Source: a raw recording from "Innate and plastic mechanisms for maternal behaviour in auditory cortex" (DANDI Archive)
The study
Pups away from the nest emit ultrasonic distress calls, and virgin female mice can learn to retrieve them while co-housed with a mother and litter. The authors imaged calcium in excitatory or inhibitory neurons of auditory cortex in female mice during tones, pup calls and calls morphed faster or slower. 'Prototypical' calls have the most common interval between syllables.

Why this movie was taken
It is one of many recordings, not chosen for what it shows. Mouse NV77 (C57BL/6), a virgin female co-housed while slowed calls were played, was imaged in vivo 24 h after first retrieving pups; a naive baseline was also recorded. Prototypical calls were played, apparently 71b, j6a and 61f from the session name; sound times are not stored. One grey panel: two-photon imaging of a calcium indicator (not named) in excitatory neurons; a cell brightens as calcium rises with firing. The 59.14 s excerpt (raw frames 952-1185 of 1220) has 232 frames, about 0.26 s apart, with a 3-frame (0.8 s) running mean, slight smoothing, fixed contrast and 1.5-fold enlargement. Brief events are blurred; motion and bleaching are uncorrected; scale is unknown and the view may be rotated or mirrored.

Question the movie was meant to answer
Which excitatory neurons, if any, change in brightness during pup-call playback, and when?

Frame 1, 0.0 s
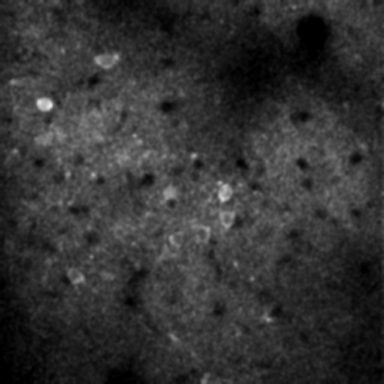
This is a patch of auditory cortex in an awake-or-anaesthetised state we are not told, from a virgin mouse that began retrieving pups a day earlier. Excitatory neurons here receive thalamic and local cortical input, while inhibitory interneurons, not labelled, restrain them. When a neuron fires, calcium enters through voltage-gated channels and the indicator brightens; the signal then decays as calcium is pumped out, typically over a second or so. The experiment asks which cells respond to prototypical pup calls after the animal has learned what they signal.

At this moment only a handful of cell bodies stand out. Several, including a small central cluster, are rings around dim centres, as expected when indicator fills cytoplasm but is kept out of the nucleus, with calcium probably low. Two somata are brighter and more filled, one within that cluster and one far from it. They could be active, but strong expression or indicator in the nucleus would look the same in a single frame. The diffuse glow between them is neuropil, the mesh of axons and dendrites; the small dark holes are probably capillaries or unlabelled cells, and the broad dark area probably lies under a surface vessel. This is a resting reference, not yet evidence of a response.

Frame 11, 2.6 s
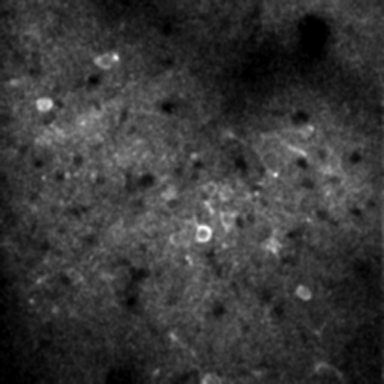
Excitatory neurons are firing in sequence rather than all together. A soma well away from the central cluster, barely detectable at first, brightens from about 0.8 s, is strongest around 1.5-1.8 s and is already fading, as expected when a short burst of spikes lets calcium in and pumps then clear it. Another soma, cut off by the border of the view, rises and falls with it. As they fade, a ring-shaped neuron in the cluster lights up sharply between 2.0 and 2.6 s. Its nucleus stays dark, so the calcium signal is cytoplasmic. The outlines of neighbouring cells hold steady, which argues against a focus shift.

The bright soma at the top of this cluster has dimmed steadily, so it was probably active at the start; the distant bright one has changed little, which favours strong expression or sustained activity. Thin processes, probably dendrites or axons, also brighten, first as long neurites on the far side of the tissue and later near the cluster, where several patches come on together at 2.6 s. That clustering could reflect shared input, perhaps a call, but without sound times spontaneous activity is equally possible.

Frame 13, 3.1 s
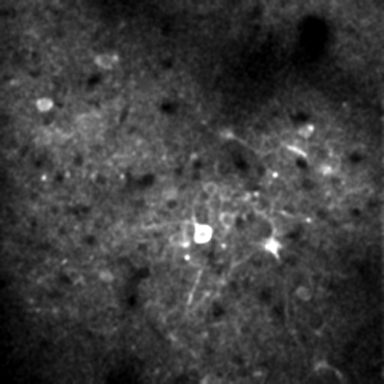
At least two excitatory neurons are now strongly active together. The ring-shaped neuron keeps climbing until its cytoplasm saturates the display, so calcium is still entering faster than pumps clear it, probably during a burst of spikes. Its dim nucleus is nearly swamped, which clipping and out-of-focus cytoplasmic light could explain without calcium entering it. A star-shaped cell nearby, only a faint patch at 2.6 s, brightens alongside it, and fine branches become visible running from it. Processes at the ring cell's edge also appear, probably dendrites invaded by back-propagating spikes, which open calcium channels there.

An oblique process and several small spots across this side of the tissue brighten too, probably dendrites or axons of other active cells, while a rounded soma beyond the star-shaped cell fades. This selective rise with opposite changes argues against a focus shift. It strengthens the case for shared input, but the running mean hides firing order and a call cannot be confirmed.

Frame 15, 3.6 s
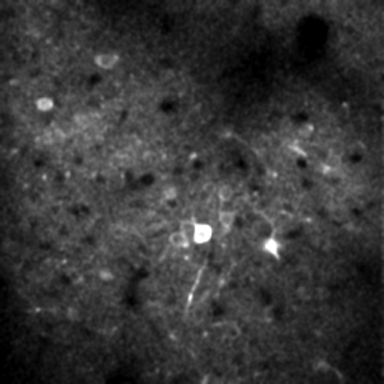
The ring-shaped and star-shaped neurons still hold high calcium, while many of the small structures that lit up with them are already dimming. The oblique process, several bright spots and the star cell's branch toward the cluster fade by 3.6 s. Thin neurites have more membrane per volume, so pumps usually clear them sooner than a soma; somatic calcium is estimated to decay about 1.5 times more slowly than in the nearby dendrite (PMC6664352). Both somata remain clipped, so continued firing and slow clearance look alike.

One process beside the cluster does the opposite, brightening along its beaded length to a peak at 3.6 s. It points toward the ring cell, but a gap leaves its parent uncertain; it could be a dendrite or a passing axon.

A faint ring above the cluster brightened with the pair, peaking at 3.1 s, and is fading by 3.6 s, so it may be a weaker partner in the same event. A neighbour and a distant soma look sharper as it fades, so a slight depth change could add to such faint changes, but it is less likely to explain the two large somatic rises. No new soma clearly joins them.

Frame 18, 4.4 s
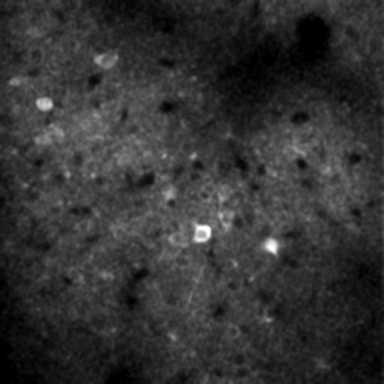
The burst is ending: in both highly active neurons, calcium is now being cleared faster than it enters, so their firing has probably slowed or stopped. The ring cell's dim nucleus re-emerges from 3.8 s and widens by 4.4 s, supporting the earlier view that clipping and cytoplasmic light had nearly swamped it. The star-shaped neuron also dims, but its soma outlasts its branches, which have almost vanished.

The beaded process loses most of its signal by 4.1-4.4 s, well before the somata return to rest. Thin neurites usually clear calcium faster, but a brief signal or slight depth change would also fit. The dimmer ring cells beside the active one fade too, while the triangular soma above them and the distant bright soma hold fairly steady, so defocus alone is unlikely to explain the decline.

A small branched structure and two spots beyond the star cell, all faintly visible at the start, brighten moderately at about 4.1 s as the pair declines, so a different process may be briefly active. No comparable somatic burst accompanies them. The cells' shared decline fits one transient network event, call-evoked or spontaneous.

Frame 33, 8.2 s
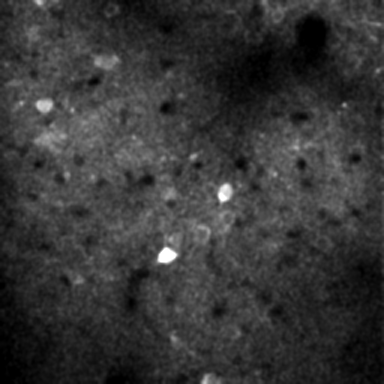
Activity passes to different excitatory neurons as the previous pair recovers: the ring cell returns to a faint outline by about 6.9 s, and the star-shaped cell almost disappears. A neuron just beyond the triangular soma, barely visible at 4.4 s, lights up as a ring by 5.1 s and fills by 6.1 s. A process toward the triangular cell, probably a dendrite, brightens with it, then fades before the soma. Its nuclear region stays bright even as clipping eases, so some indicator and slower calcium changes may be nuclear, although a shallower optical cut would look similar.

A second neuron, at the cluster's opposite end, appears by 6.9 s, saturates by 7.4 s and briefly shows a process. The soma at the border of the view, active near 1.8 s, fires again just before it, peaking at 7.2 s, and distant neurites flare around 6.9 s. These staggered bursts weaken my single-event reading; successive calls or spontaneous firing would both fit. Faint rings and fibres newly visible along one tissue edge at 8.2 s may partly reflect tissue movement.

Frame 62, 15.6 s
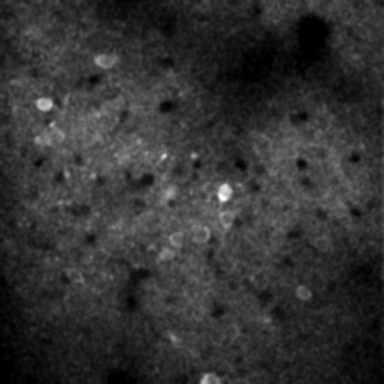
The same excitatory neuron fires strongly a second time, now with several other cells. The cell beyond the triangular soma keeps clearing calcium until about 12.3 s, then fills and clips by 13.1 s, with its process toward the triangular cell bright again; by 15.6 s it is recovering. Its darker centre at 11.8 s weakens my suggestion of nuclear indicator, because clipping or out-of-focus cytoplasmic light could explain the earlier filling, although slow nuclear calcium clearance remains possible.

The neuron at the cluster's opposite end does not approach rest until about 11.3 s, then brightens again from 13.1 s, more weakly and without clipping, and holds until about 15 s. A small ring cell across the dark branching area brightens at 13.3 s and then fades. The soma at the border of the view is bright again from about 12.3 s to 16 s, and the isolated soma that fired near 1.8 s returns more weakly at 14.3-15.4 s. Edge structures seen at 8.2 s reappear at 13.1 s, so a depth shift may contribute to the fainter changes, but hardly to the large repeat burst.

The shared onset near 13 s could reflect common input, perhaps a call. Recurrence in individual cells could equally be spontaneous bursting.

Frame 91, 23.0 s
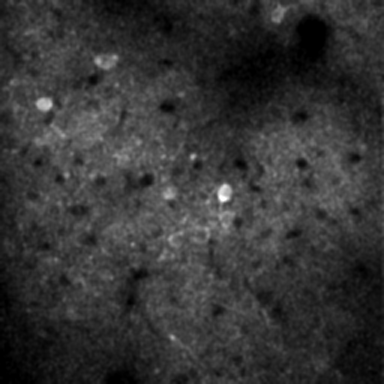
The neuron beyond the triangular soma completes another cycle of calcium clearance and firing. It fades to a ring with a darker centre by 19.5-20.2 s, then clips from about 21.2 s with its process bright again, and is clearing by 23.0 s. The returning dark centre again argues against much nuclear indicator. Strong signals near 6, 13 and 22 s make recurrence clearer, but their roughly 7-9 s spacing could reflect repeated calls or intrinsic and network rhythms.

Other excitatory activity falls between these bursts. A compact spot on the distant rimmed soma peaks at 16.9 s and recovers more weakly at 21.8 s; it may be a proximal dendrite or an adjoining cell. The neuron at the cluster's opposite end brightens a third time at 17.4-18.2 s. The long neurites first seen near 1.5 s then light up again, so they probably belong to one recurrently active source, and the distant bright soma peaks at 18.7 s, so it is probably not merely a strong expresser. A neuron beside the dark vessel region appears with its processes at 21.8 s and peaks just after the recurrent neuron. Slight depth changes could contribute to the fainter events.

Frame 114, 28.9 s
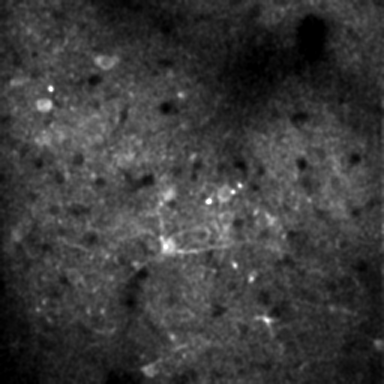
Excitatory activity here switches from one repeatedly firing cell to a broad, abrupt event that largely bypasses it. The neuron beyond the triangular soma did not simply recover after 23.0 s: it clips again at 24.1-25.1 s, probably from renewed spiking, then clears calcium to a faint soma by 28.9 s. That extra rise weakens the regular 7-9 s rhythm I suggested. The neuron beside the dark vessel region rises again with it at 24.3-24.8 s, as it did near 22 s, so these two cells may share input. The long neurites seen near 1.5 and 18 s light up a third time at about 25.3 s.

Between 27.9 and 28.9 s, a neuron at the cluster's edge, next to the opposite-end neuron but distinct from it, lights up with several long processes, probably dendrites carrying calcium from back-propagating spikes or strong synaptic input. Scattered bright spots, a small branched structure and a soma with its process at the tissue edge appear too. Such synchrony suggests shared input, perhaps a call or a spontaneous network event. The ring cells and distant somata stay recognisable, so a depth shift may add to the fainter changes but hardly explains the whole event.

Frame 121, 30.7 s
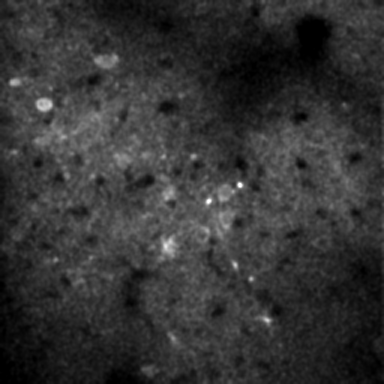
The broad event is ending, with calcium now being cleared faster than it enters. The neuron at the cluster's edge climbs a little further to about 29.2-29.4 s, then its long processes fade from 29.7 s and are almost gone by 30.2 s, while its soma dims more slowly. The edge soma and its process follow a similar course, consistent with one shared transient and faster clearance in thin dendrites.

Tissue movement may have added to the event: as the processes vanish, ring cells sharpen and a thin dark line, perhaps a capillary, appears beside them. The small branched structure and two nearby spots behave differently. They dim together to a minimum near 30.0 s, then partly return by 30.5 s as a faint neurite beside the triangular soma appears in line with them. The rest of the tissue sharpens steadily through this dip, so a second brief calcium rise along one process looks likelier than a general depth shift, though local movement is possible. Refocusing could also account for the clearer rim of the distant bright soma and the brightening oval body near it, so I would not count these as responses.

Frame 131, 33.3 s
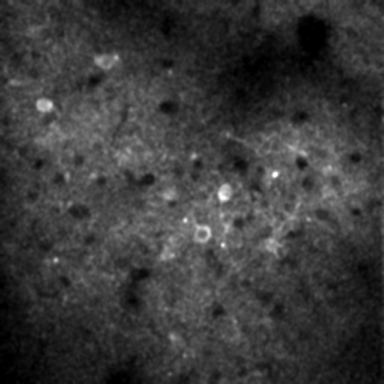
The neuron beyond the triangular soma fires strongly again, and as it recovers a different group of excitatory cells becomes active. Its cytoplasm and the process toward the triangular cell brighten by 31.2 s, but its nucleus fills only around 32.0 s and stays bright as the rim fades. That lag revives my idea of slow nuclear calcium with some nuclear indicator, though a depth shift could mimic it. Its previous two onsets were about 7 and 10 s earlier, so this burst partly restores the loose recurrence I had weakened. The neuron at the cluster's opposite end brightens moderately after it, peaking near 32.3 s, as the cluster-edge neuron beside it fades.

A process near the star-shaped cell appears faintly by 32.8 s. By 33.3 s a ring cell in the cluster has brightened sharply, with its nucleus still dark, along with a star-shaped cell, its branches and scattered spots. These look like the partners active near 3 s, so probably a connected ensemble or one sharing input is being re-engaged, by a call or spontaneously. The triangular soma's outline blurs meanwhile, so movement may add to the fine processes, but less plausibly explains the ring cell.

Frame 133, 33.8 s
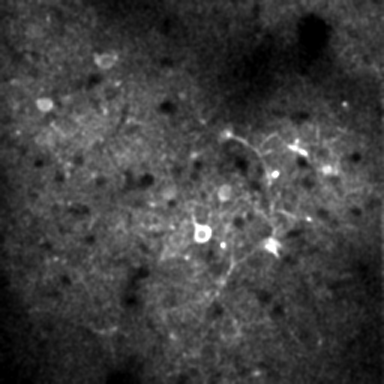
The excitatory ensemble I suspected at 33.3 s is now strongly active, with calcium still entering faster than it is cleared. The ring cell's cytoplasm clips by 33.5 s and a short process at its edge brightens, while its nucleus stays comparatively dim. The star-shaped cell follows, clipping over much of its soma by 33.8 s as long branches light up on both sides. One runs past the cluster and forks; others appear to join the curved process near the dark vessel region, though gaps leave that link uncertain. These are probably dendrites carrying calcium from back-propagating spikes, perhaps with strong synaptic input.

The oblique process and nearby spots brighten again too, closely matching the pattern near 3 s. The two onsets are 30.7 s apart. In this mouse's baseline recording the same ring cell, curved process and spots also light up twice, 30.7 s apart and at the same point in that cycle counted from the start of recording. Such locking favours input driven by the playback, probably one call in a repeating sequence, over spontaneous recurrence, although sound times are not stored. Meanwhile the neuron beyond the triangular soma keeps clearing calcium. A few fine fibres swap visibility, so slight movement may contribute, but it cannot easily explain both somatic rises.

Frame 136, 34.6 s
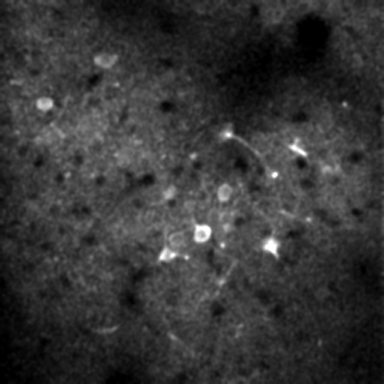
The ensemble is passing its peak: calcium entry is slowing, and the thin processes lose signal before the cell bodies. The ring cell's cytoplasm stays bright but its rim thins by 34.6 s and its edge process fades. The star-shaped soma remains clipped while its branch toward the fork vanishes at 34.3 s. This repeats the order near 4 s, as expected if pumps clear thin dendrites faster than somata.

On the ring cell's side away from the star cell, a wedge-shaped neuron goes from a hazy patch at 33.8 s to nearly clipped by 34.6 s, with a short process. It is the neuron at the cluster's opposite end that saturated near 7.7 s and brightened again near 13, 18 and 32 s. It stayed dark when the ring and star cells fired near 3 s, so it is not a constant partner. Its own firing is plausible, but a faint ring neuron beside it sharpens at the same time, so tissue moving back into focus probably contributes. The same movement may hasten the branch loss: a far piece of the forked process and the upper curved process stay visible after their links fade. Clearance alone therefore need not explain the whole sequence.

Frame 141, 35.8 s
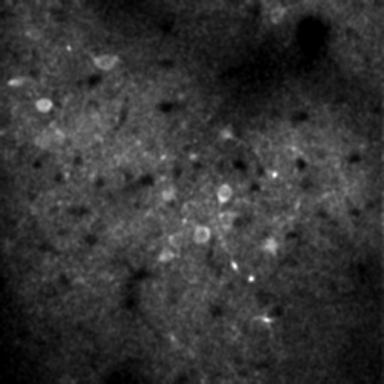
The ensemble is shutting down: calcium now leaves the ring and star-shaped neurons faster than it enters, and both somata fall well below clipping by 35.8 s. The wedge-shaped neuron at the cluster's opposite end drops quickest, by 35.1 s, while the ring neuron beside it stays recognisable, so a brief transient of its own remains likely. The curved process near the vessel fades too, but the bright spot at its end persists.

As they decline, a beaded neurite beside the ring cell, two bright spots beyond it and a small branched structure brighten from about 34.8-35.1 s, peaking near 35.6 s. Their alignment suggests one dendrite or axon weaving through the optical plane. The spots and branched structure occupy the same places as those that brightened near 4 s and near 29 s, so their source is probably active again.

Movement is an alternative: the triangular soma sharpens, a capillary-like dark line reappears and edge cells emerge together. The neuron beyond the triangular soma regains a dark centre and brighter rim, which refocusing or early refiring could explain.

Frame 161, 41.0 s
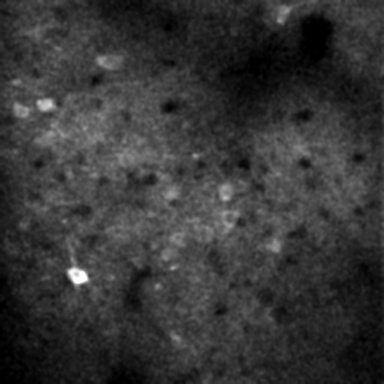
The neuron beyond the triangular soma fires again while the ring and star-shaped ensemble recovers. Its soma brightens from 35.8-36.1 s, peaks near 37.4 s and then clears gradually, so early refiring now looks likelier than refocusing for its change at 35.8 s. Coming only about 5-6 s after its last burst, this makes the recurrence looser still. The spot on the distant rimmed soma brightens alongside it at 36.6-37.6 s, as it did near 22 s, and a hazy soma between the cluster and the distant bright soma flares briefly at 37.6 s. The beaded neurite and its bright spots fade meanwhile.

Between 40.4 and 41.0 s, the small ring cell across the dark branching area, which brightened briefly near 13 s, lights up to clipping, with one process, probably a dendrite, extending from it. Such a steep rise suggests a burst of spikes. The tissue shifts at the same time and the ring cells blur, so the newly visible soma beside the distant bright one and the brighter edge cell may reflect movement. That explains the clipped neuron less well, but whether a call drove it remains unknown.

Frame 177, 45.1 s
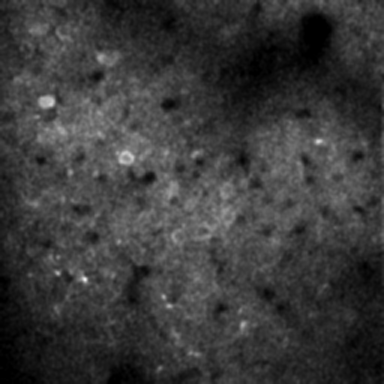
The neuron across the dark branching area stops firing and recovers alone, then a different excitatory cell takes over. Its process is gone by 41.7 s, but its soma stays clipped around a darker nucleus, then falls to a faint ring by 43.8 s. This roughly two-second decline fits pumps clearing calcium after one burst, though the tissue stays displaced meanwhile. The soma beside the distant bright one and the edge cell both vanish by about 41.7 s, supporting my suspicion that movement revealed them.

A ring cell between the cluster and the distant bright soma, only hazy at 43.8-44.3 s, brightens sharply by 45.1 s while its nucleus stays dark. It is probably the hazy soma that flared at 37.6 s. Several scattered spots appear with it, probably dendrites or axons, including two where the recovered neuron had been; a small process in the lower tissue was already bright from about 43.3 s. This could be shared input, but the cluster's rings also blur and resharpen repeatedly, so a depth shift may expose some spots. The neuron beyond the triangular soma shows no clear new burst.

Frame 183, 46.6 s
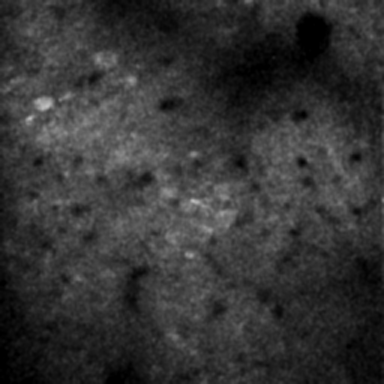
Tissue movement, more than calcium clearance, probably ends this episode. The ring cell between the cluster and the distant bright soma stays bright with a dark nucleus until 45.6 s, then becomes a dimmer filled disc by 45.8 s and is gone by 46.6 s. An optical plane sliding from a cell's middle to its cap would do this, whereas the neuron across the dark branching area needed about two seconds to clear. The cluster's rings give way to angular outlines and short bright lines as the distant bright soma changes shape, so the ring cell's firing may outlast its visibility.

Beside that distant soma, small spots brighten from 45.3 s, before the main shift, and peak near 45.8 s; a process on its other side follows, and both then fade. These may be dendrites or axons carrying a brief calcium transient, but movement could reveal them. A spot beside the ring cell peaks at 45.8-46.1 s and could be its dendrite entering the plane. The spots in the lower tissue mostly vanish, weakening the case for shared input at 45.1 s.

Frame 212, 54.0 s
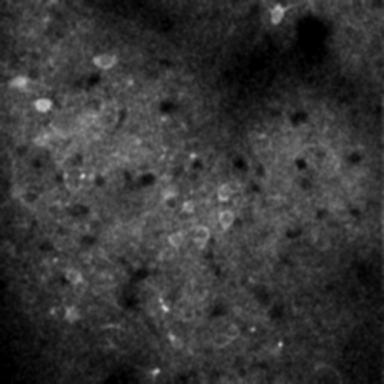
As the tissue settles back toward its earlier plane, excitatory activity moves through dendrites or axons and then into other cell bodies. The ring cell between the cluster and the distant bright soma reappears as a filled disc, peaking at 47.6 s, so it was probably still active or fired again while the plane cut near its cap. Near the distant bright soma, a compact spot flares from 47.1 s and fades after 48.9 s.

A second spot stays bright from about 48.6 to 51.7 s, suggesting sustained calcium in a process crossing the plane. At 51.2-51.7 s the long neurites seen near 1.5, 18 and 25 s light up again, passing through the first spot's position, so that spot was probably part of them. A soma at the tissue edge brightens with its processes, as does the neuron beside the dark vessel region, which peaks near 52.0 s, dims by 53.5 s and is rising again at 54.0 s. This could be shared input.

The neuron across the dark branching area, active near 13 and 41 s, brightens a third time at 52.7-53.0 s, then fades as spots appear in the lower tissue. Sharper rings at 54.0 s mean depth could contribute to those spots. The cluster shows no comparable burst.

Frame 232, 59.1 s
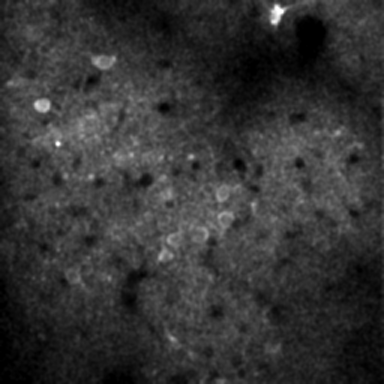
The excerpt ends with one excitatory neuron repeatedly active while most of its neighbours are near rest. The neuron beside the dark vessel region, only moderately bright at 54.0 s, peaks near 54.8, 56.6 and 58.6 s and dims clearly between, with its process still visible. Each new rise begins before the soma has cleared, so calcium probably enters in successive bursts about two seconds apart rather than continuously. Small depth changes may add to these swings.

At 55.8-56.1 s the wedge-shaped neuron at the cluster's opposite end brightens with scattered spots and short processes, and the star-shaped neuron brightens weakly with its branches, but the ring cell does not join them; most dim by 56.6 s. The wedge-shaped neuron nearly vanishes at 58.4 s and returns weakly as the neighbouring rings sharpen, so movement contributes, but its brighter first appearance favours a brief calcium rise. The lower-tissue spots and the soma beside the distant bright one fade.

The neuron beyond the triangular soma shows no clear burst after 37.6 s, which further weakens my suggested rhythm. Without sound times, none of the responses in this interval can be assigned to calls.

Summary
Excitatory neurons of auditory cortex integrate thalamic and local cortical input, with unlabelled interneurons restraining them. Firing admits calcium, which brightens the indicator until pumps clear it. Here activity was sparse and passed between cells.

A ring-shaped and a star-shaped neuron fired together near 3 s and again near 33.5 s, with many of the same fine processes. The neuron beyond the triangular soma, already bright at 0.0 s, fired repeatedly: strong signals came near 6, 13, 22, 24.5, 32 and 37.4 s, then no clear burst. The neuron at the cluster's opposite end clipped from 7.4 s and brightened again, more weakly, near 13, 18, 32, 34.6 and 56 s. A broader event engaged a cluster-edge neuron and many processes at 28-30 s. The neuron across the dark branching area brightened near 13 and 53 s and clipped at 41.0 s. The neuron beside the vessel fired near 22 and 24.6 s and in repeated bursts from 52 s to the end. Thin processes usually dimmed before somata, consistent with faster clearance. Tissue movement altered many fainter structures, especially at 41-47 s.

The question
The movie shows which neurons brightened and when; comparison with other recordings suggests which were driven by sound. The ring-star events are 30.7 s apart. In this mouse's baseline recording the same ring cell, a faint ring near it, the curved process and nearby spots also light up twice, 30.7 s apart and at the same point in the cycle counted from the start of recording. In another mouse hearing frequency sweeps, shared activity recurs every 10.2 s, close to the same point in that shorter cycle. A fixed 10.2 s trial interval with three calls in turn would produce this, so the ring-star ensemble was very probably driven by one call. Its identity is unknown and the schedule is inferred, not stored.

The broad event at 28-30 s and most bursts of the neuron beyond the triangular soma do not fall on that schedule and are more likely spontaneous. The joint onset near 13 s falls on it but was not repeated clearly. Most other somata stayed near rest, and the triangular soma and the ring neuron beside the ring cell changed little. Because the ring cell and many fine processes already responded at baseline, learning did not create this response; differing display contrast and depth prevent comparing its size.

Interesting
1. The ring and star-shaped neurons brightened together twice with a similar oblique process, locked to the recording cycle. They may be connected, share call-driven input, or both. I am confident of the co-activity and fairly confident that playback drives it. Sound-stamped recordings with omitted calls would test the drive; paired recording or single-cell photostimulation would test connection.

2. The neuron beyond the triangular soma burst at irregular intervals of about 3-8 s, then showed no clear burst after 37.4 s. Intrinsic bursting, spontaneous network input or a change of brain state could explain this; most onsets do not follow the 10.2 s spacing. The bursts are clear; a regular rhythm is not supported. Alternating calls with silence while tracking pupil and running would help.

3. A line of spots ending in a small branched structure is visible at 0.0 s, brightens near 4, 29, 30.5 and 35.6 s, and is absent at 59.1 s, although the cluster's rings look similarly sharp. It may be one dendrite or axon with intermittent calcium. I am fairly sure activity contributes, because the spots rise and fall together without a matching focus change; slight local depth shifts remain possible. Fast volumetric imaging with a calcium-insensitive marker would trace its parent and correct for movement.

